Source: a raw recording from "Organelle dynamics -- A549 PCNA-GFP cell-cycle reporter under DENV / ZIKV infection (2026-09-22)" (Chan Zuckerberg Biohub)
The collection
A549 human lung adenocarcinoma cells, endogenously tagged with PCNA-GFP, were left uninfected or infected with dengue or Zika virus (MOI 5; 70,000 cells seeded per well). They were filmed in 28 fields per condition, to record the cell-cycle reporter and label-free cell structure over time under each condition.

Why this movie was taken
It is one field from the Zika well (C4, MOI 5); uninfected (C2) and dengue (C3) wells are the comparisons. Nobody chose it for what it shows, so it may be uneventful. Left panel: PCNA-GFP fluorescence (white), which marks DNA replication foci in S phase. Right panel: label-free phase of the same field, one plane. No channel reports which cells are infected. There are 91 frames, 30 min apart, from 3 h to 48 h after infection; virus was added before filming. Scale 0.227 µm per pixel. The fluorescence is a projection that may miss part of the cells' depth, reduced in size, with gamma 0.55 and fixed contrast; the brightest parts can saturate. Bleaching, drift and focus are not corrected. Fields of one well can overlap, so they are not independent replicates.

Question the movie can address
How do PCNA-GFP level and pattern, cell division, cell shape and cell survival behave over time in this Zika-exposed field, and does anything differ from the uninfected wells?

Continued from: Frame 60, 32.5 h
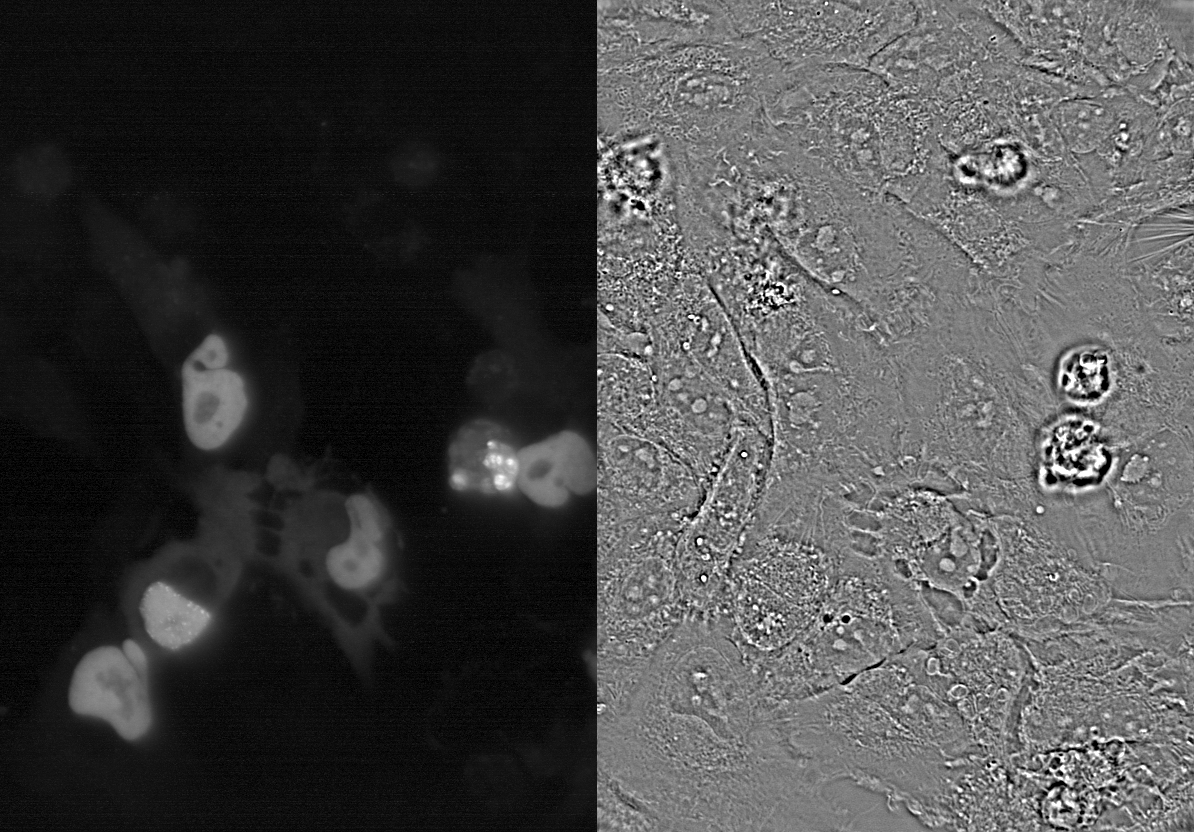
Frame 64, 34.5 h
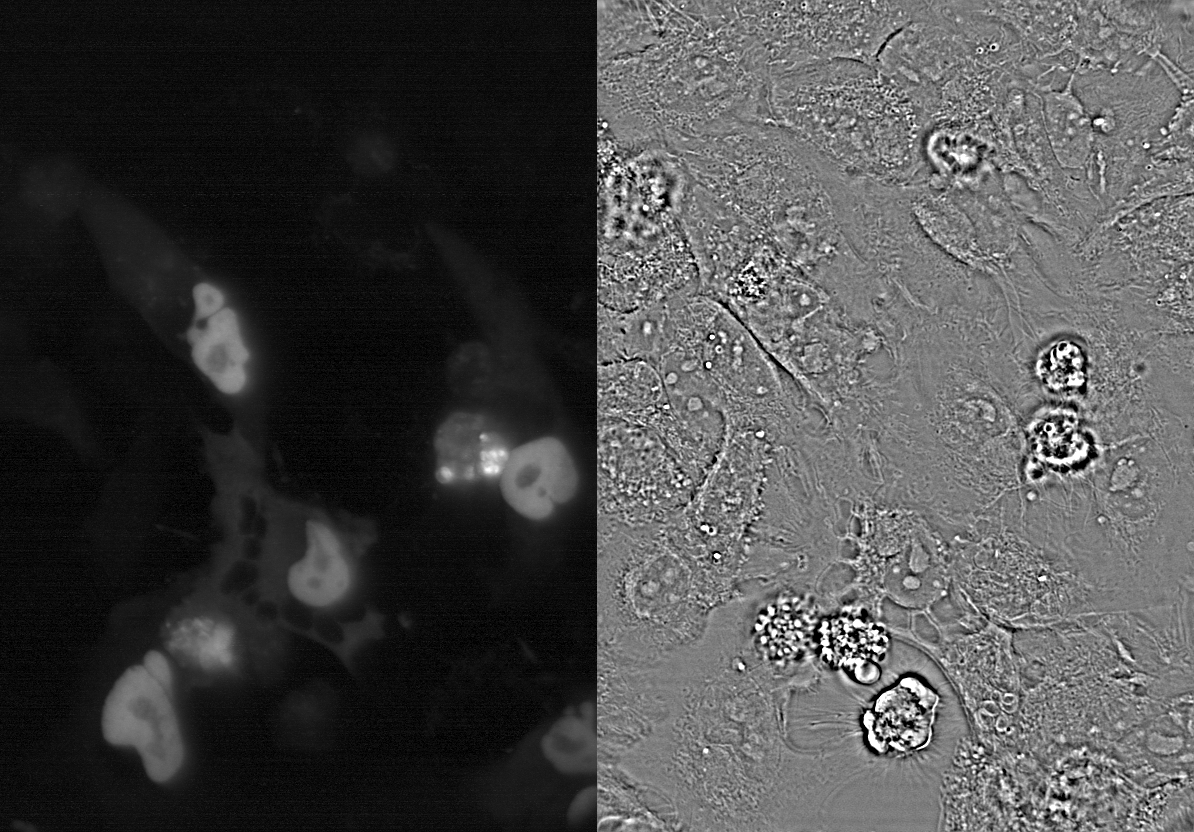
The partner paired cell dies before finishing S phase, almost certainly by apoptosis. At 32.5 h its nucleus still carries replication foci and is flattened against a rounded, PCNA-poor cytoplasmic zone; by 33.5 h the nucleus has condensed inside a contracted, blebbing cell, and by 34.0 h it is broken into globules. After more than 20 h of replication, fatal replication stress is possible. The flattened nucleus and cleared zone resemble Zika's perinuclear factories in other cells, but infection is unmarked here.

By 34.0 h an unlabelled neighbour and a third, barely labelled cell also round up and bleb, opening bare substrate. Death seems likely for both, though the third could still divide. Clustering suggests shared infection or stress, without establishing either.

The surviving left paired nucleus stays smooth about 4.5 h after clearing its foci, without mitosis, roughly twice the earlier G2s, so a G2 delay is now plausible. The crescent-nucleus daughter keeps its holes yet remains spread, so they do not signal imminent death.

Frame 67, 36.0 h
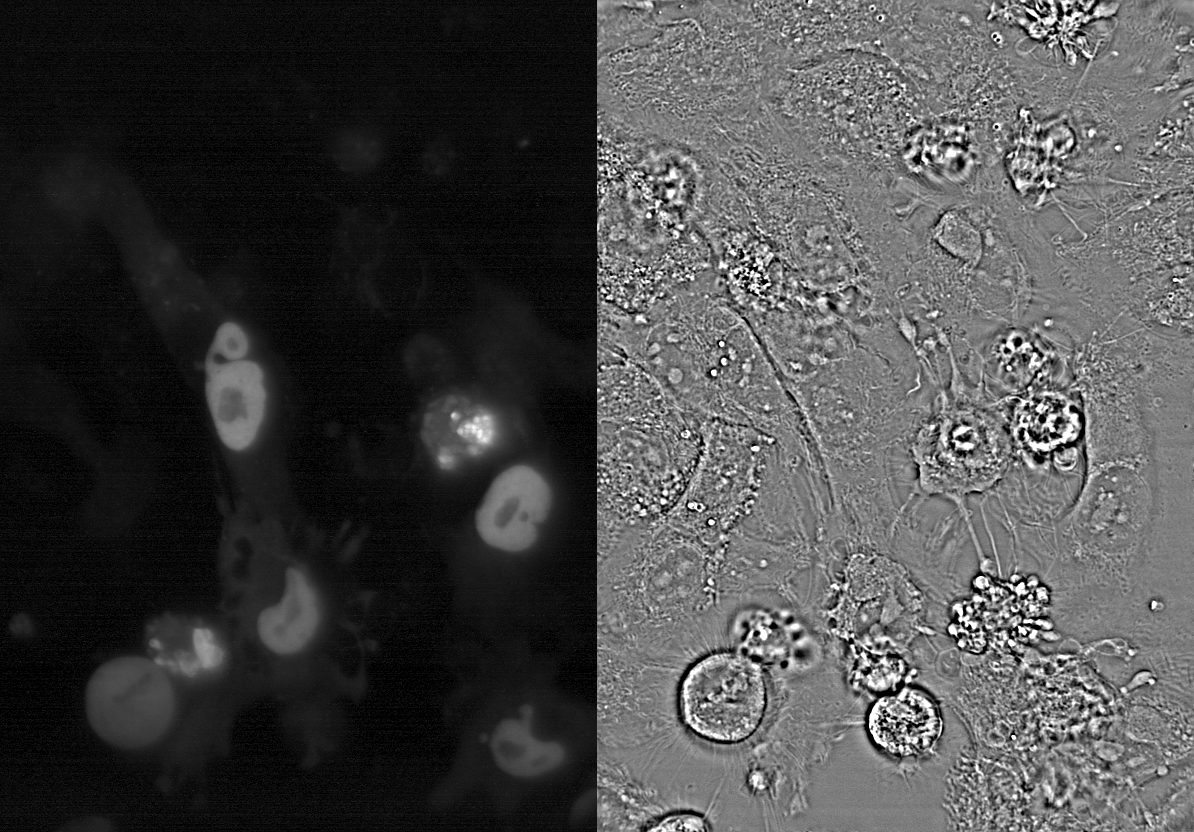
The surviving paired cell enters mitosis, so the G2 delay was temporary: envelope breakdown comes about 5 h after its last S-phase foci, against roughly 2 h for earlier cells. Its smooth PCNA floods the cytoplasm by 35.0 h, and by 36.0 h the cell is a sphere crossed by a thin PCNA-poor band, probably aligned chromosomes. The earlier cells had split within about an hour of their last intact nucleus; this one remains undivided after 1.5 h, so prolonged metaphase is possible.

The barely labelled third cell loses its blebs and becomes a sphere. It blebbed violently before rounding, and its contents are coarsely mottled like the neighbouring corpse, with no chromosome band, so death remains likelier than mitosis.

Elsewhere death probably accelerates. Unlabelled cells near the top collapse by 35.0–35.5 h, one beside the first apoptotic body contracts onto retraction fibres, and another becomes a grape-like blebbing cluster. This fits spreading cytopathic damage, but infection remains unmarked. The crescent-nucleus daughter's margin turns ragged. A labelled cell near the corner, almost certainly its sister returning from the field edge, has a deeply notched nucleus with a small bud, much as at 29 h. Both older daughters remain focus-free.

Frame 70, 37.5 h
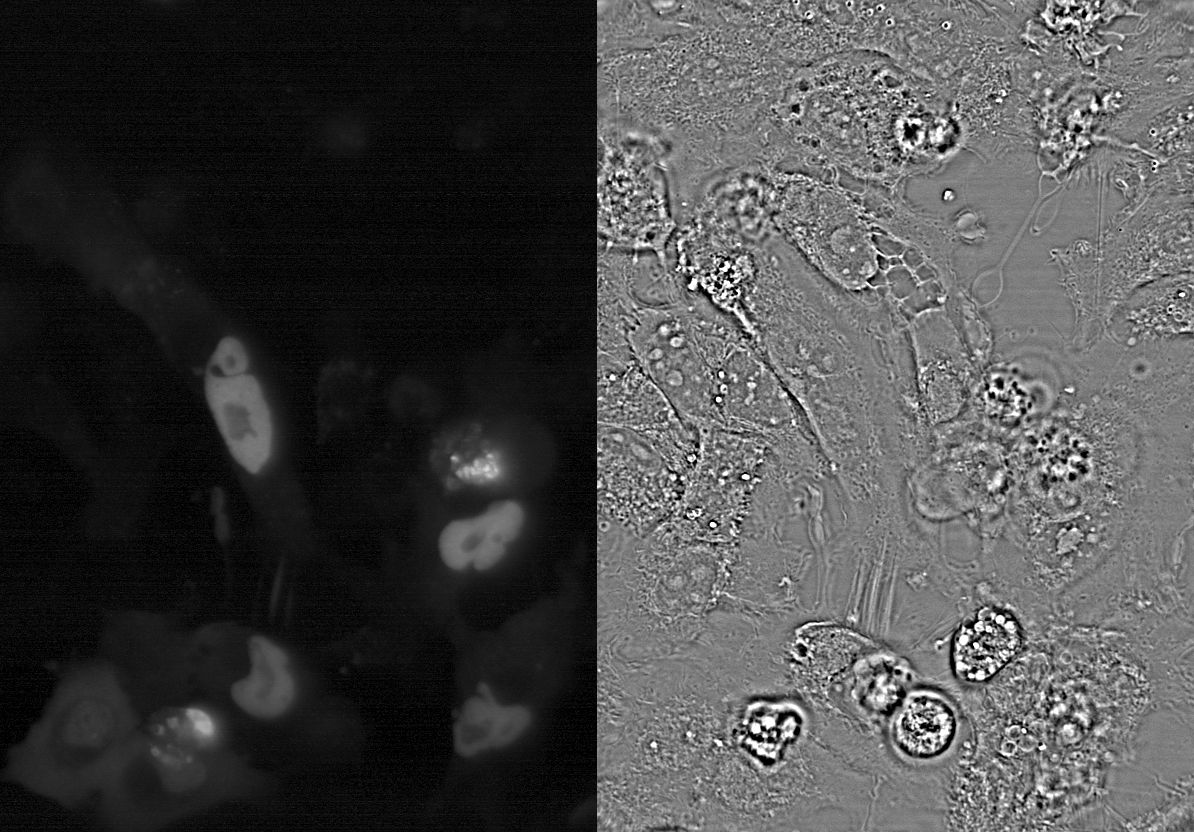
The surviving paired cell completes mitosis, so its slow S phase and delayed G2 did not prevent chromosome separation. Two blebbing daughters stand apart by 36.5 h, about 1.5 h after envelope breakdown, only modestly slower than the earlier divisions. Both are flat by 37.0 h, but an hour after splitting PCNA still fills their cytoplasm and only faintly marks a nucleus in the clearer one. Import seems slower than in earlier daughters, though overlap with their dead neighbour's fragments hampers the comparison.

The crescent-nucleus cell withdraws its upper processes, leaving GFP-containing strands behind, yet keeps its nucleus and cytoplasmic PCNA, so it is retracting rather than dying. The cell that had contracted beside the first apoptotic body does not recover: its body breaks down at 36.5 h, and from 37.0 h a thin membrane balloons from it around a small remnant, as in swelling and late membrane failure. The grape-like cell compacts, supporting apoptosis; the mottled sphere stays undivided, as expected of a corpse.

Large clear compartments with thin walls appear near the top by 37.5 h, perhaps vacuoles or retraction gaps. The older daughters still lack foci about 26 h after division.

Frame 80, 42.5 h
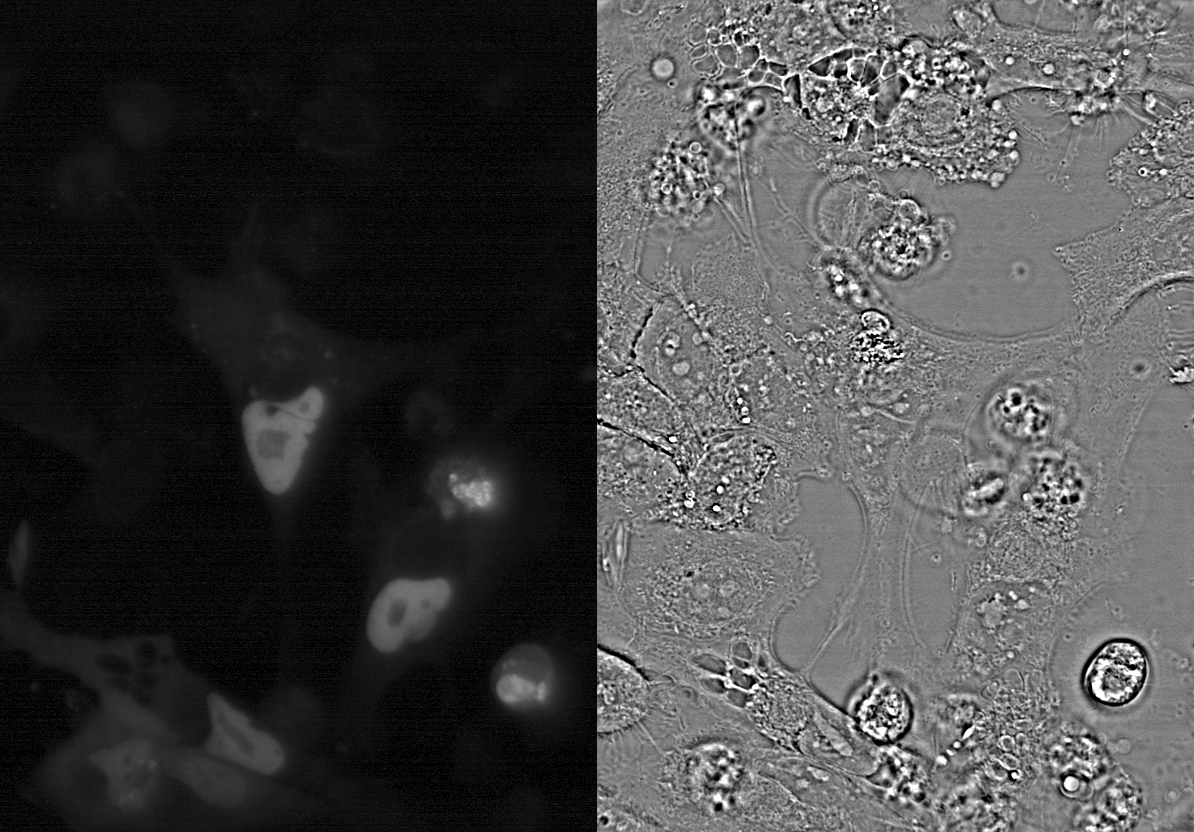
Another labelled cell dies, almost certainly by apoptosis: the notched-nucleus cell near the corner, in all likelihood the right younger daughter, blebs by 38.5 h, rounds by 39.0 h, and by 40.0 h is a smooth sphere with PCNA clumped against one side. It had shown no replication foci in the roughly 18 h since its birth, so death is not confined to S phase or mitosis. Diffuse GFP persists in it, suggesting a sealed membrane, whereas the dead paired cell loses its bright fragments and refractility between 39.0 and 41.5 h, probably by late membrane rupture.

The unlabelled cell with large clear compartments contracts, blebs and ends as granular remains beside a balloon-like membrane by 41.0 h, linking vacuolation with death there. The mottled sphere shrinks and turns granular by 42.5 h without ever dividing, completing its decay.

The newest daughters still hold much cytoplasmic PCNA about 6 h after division. Both older daughters stay focus-free at 31 h; the right one's nucleus now caps a rounded, PCNA-poor zone, possibly a viral factory, though infection is unmarked.

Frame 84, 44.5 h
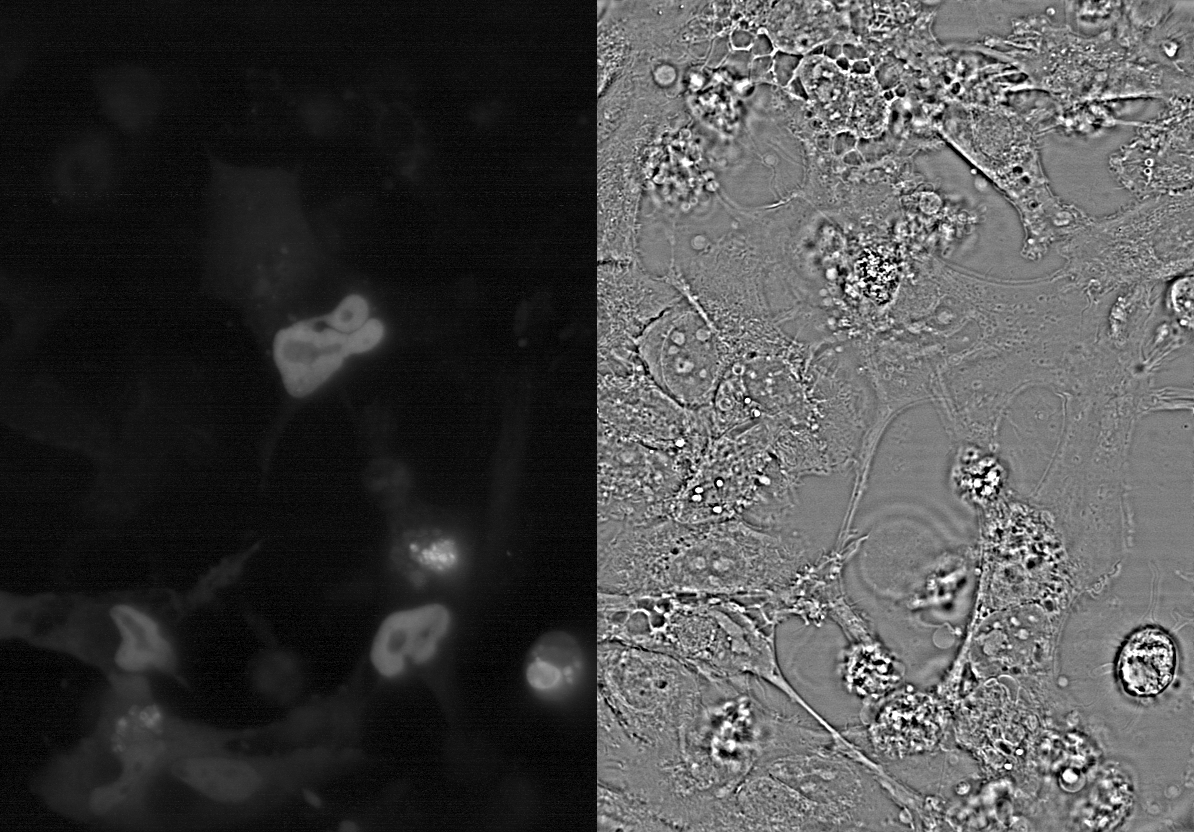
The older left daughter's nucleus survives strong deformation as its cell migrates or contracts. From 43.0 to 44.0 h a lobe protrudes and almost separates, then folds back by 44.5 h as the cell's long tail pulls in. PCNA stays smooth and no brighter, unlike in an apoptotic nucleus, so cytoskeletal force is likelier than death. Its sister's nucleus becomes more notched; both still lack foci 33 h after division, reinforcing prolonged G1 or quiescence.

The crescent-nucleus cell is under similar tension. Its nucleus stretches thin at 43.5 h and recoils by 44.0 h, leaving a PCNA-containing piece behind, either torn-off nucleus or tail cytoplasm. Its holed cytoplasm persists, so vacuolation has not yet killed it.

The former smooth sphere loses its refractile outline, supporting death. An unlabelled left-edge cell rounds at 43.0 h and its area is flat by 43.5 h, from rapid division or transient contraction. The bright granules near the newest daughters track a granular corpse, so they are probably debris rather than replication foci.

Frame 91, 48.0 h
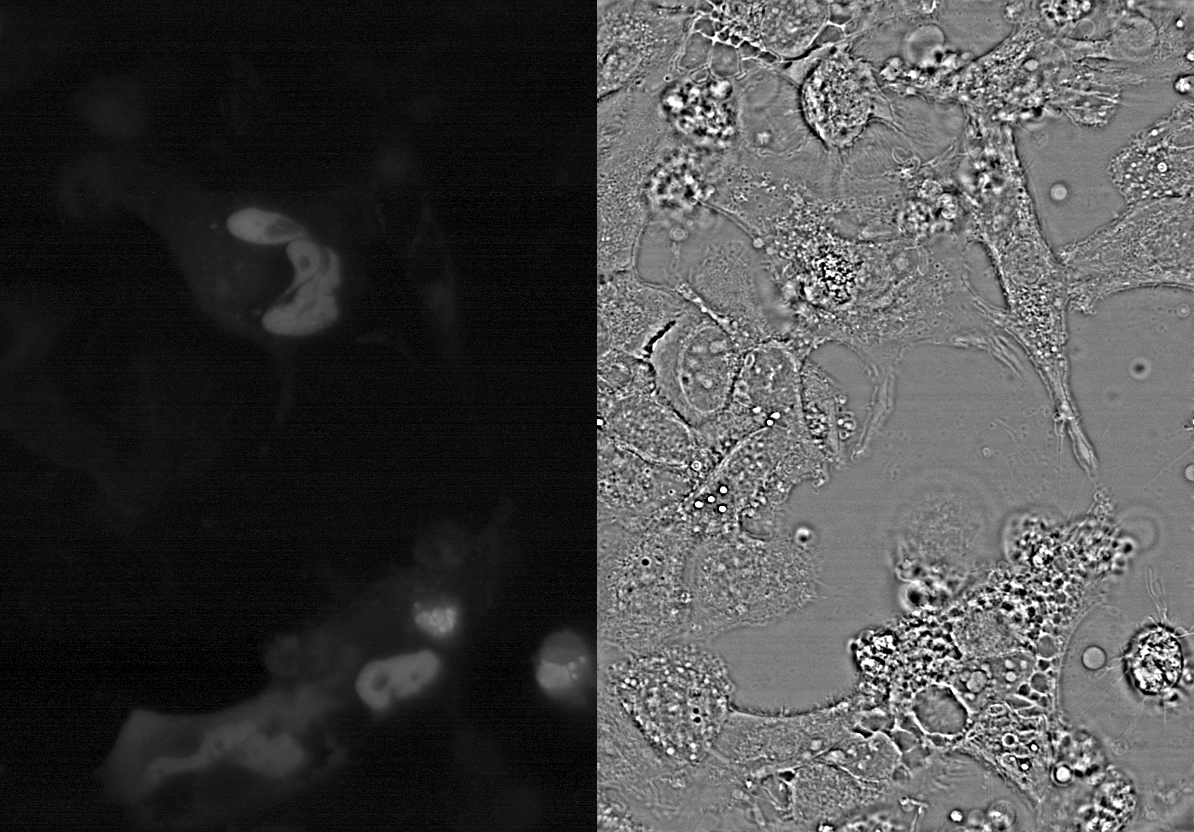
The crescent-nucleus cell probably dies by membrane rupture. It draws to the field edge by 46.0 h, with its nucleus squeezed into a wedge; at 47.0 h it recoils into view, blebbing, with its nuclear PCNA already much dimmer; by 47.5 h its body and GFP are both gone, as if it leaked and detached. The flat GFP-negative cell there is a neighbour present beforehand. Sealed apoptotic bodies nearby keep their GFP.

Clear vacuoles expand where the older right daughter meets one of the newest daughters, whose PCNA-filled cytoplasm develops matching holes; one becomes nearly nucleus-sized, yet the older daughter's nucleus stays smooth. Its sister sheds tail fragments and its nucleus folds into a lobed C around a granular, PCNA-poor zone, perhaps a viral factory, although a corpse may overlie it. Neither has shown replication foci in 36 h. The newest daughters still hold much cytoplasmic PCNA after 11 h, but uninfected daughters of similar age can too, so this need not mean a damaged envelope.

An unlabelled cell rounds at 46.0 h and is two flat cells by 46.5–47.0 h, so division continues. Late death and vacuolation fit Zika damage, and three uninfected fields stay closed and largely free of corpses, but infection is unmarked.

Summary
PCNA clamps polymerase to DNA, so its pattern reports replication, while its spread through the cell marks nuclear envelope breakdown. Early on, the cycle ran normally. One labelled cell finished S phase by about 9 h and divided at 11–11.5 h. The middle cell replicated from about 6.5 to 17.5 h and divided at 20–20.5 h. The paired nuclei progressed slowly: the left one replicated from 12.5 to about 30 h and divided by 36.5 h, while the right one, replicating from 8.5 h, died near 33.5 h with foci still present shortly before. I saw no labelled nucleus in this field enter S after 12.5 h.

Death began with apoptosis of the upper labelled cell at 16 h, followed by scattered unlabelled cells at 18 and 26 h; it became frequent from about 29 h and continued with vacuolation, ballooning membranes and probable rupture by 47.5 h. Both daughters of the middle cell appear to have died without replicating. By 48 h much of the cell sheet had opened, yet some cells survived and a few unlabelled cells still divided. Zika damage fits this timing, but infection is unmarked.

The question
PCNA pattern and division are clear in a handful of labelled cells: foci at 3, 12 and 20 h, mitotic spread at 20 h, and mainly smooth, deformed nuclei at 34.5 and 48 h. Absolute PCNA level is less reliable because bleaching, focus and cell loss are uncorrected. Division persisted but became rarer among labelled cells, shape shifted from spread sheets toward retraction and vacuolation, and death rose. Three uninfected fields differ most in survival: their sheets close and stay closed to 48 h, with no comparable build-up of corpses, and labelled nuclei keep entering S phase after 40 h. Two other fields of the Zika well also gather corpses from about 25–30 h, and at least one has a later S-phase entry, so replication was not shut off well-wide. This is one well per condition, with possibly overlapping fields and few labelled cells, so the difference is suggestive rather than statistical.

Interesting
1. Both daughters of the first division remained without foci for 36 h. In an uninfected field two sisters entered S about 8–9 h after birth, but other uninfected daughters also stayed focus-free for roughly 27–31 h, so prolonged G1 or quiescence is not specific to infection. Damage carried over from the mother's S phase can cause it through p53 and p21 [PMC5364389]; crowding, light stress or infection could add to it. EdU, p21 and phospho-Rb staining with a viral-antigen stain would test it.

2. The left paired cell had an S phase of about 17.5 h and about 5 h in G2, against roughly 11 and 2 h in the middle cell. Some uninfected nuclei took 15–16 h in S, with G2 of about 2–3 h, so the long G2 is the more unusual part. Its daughters' persistent cytoplasmic PCNA also occurs in uninfected daughters and is weak evidence of import failure. The timing is fairly secure, the mechanism speculative; γH2AX and phospho-Chk1 would help.

3. Several nuclei flattened or curved around rounded, PCNA-poor zones, first in the right paired cell by about 24–26 h, before it died, and vacuoles later expanded nearby. Zika replication vesicles cluster on one side of the nucleus in A549 cells [PMC13288479], so these may be viral factories, but migration forces or an overlying corpse could bend nuclei. My confidence is low to moderate; dsRNA, NS3 and ER-marker imaging of the same cells would decide.

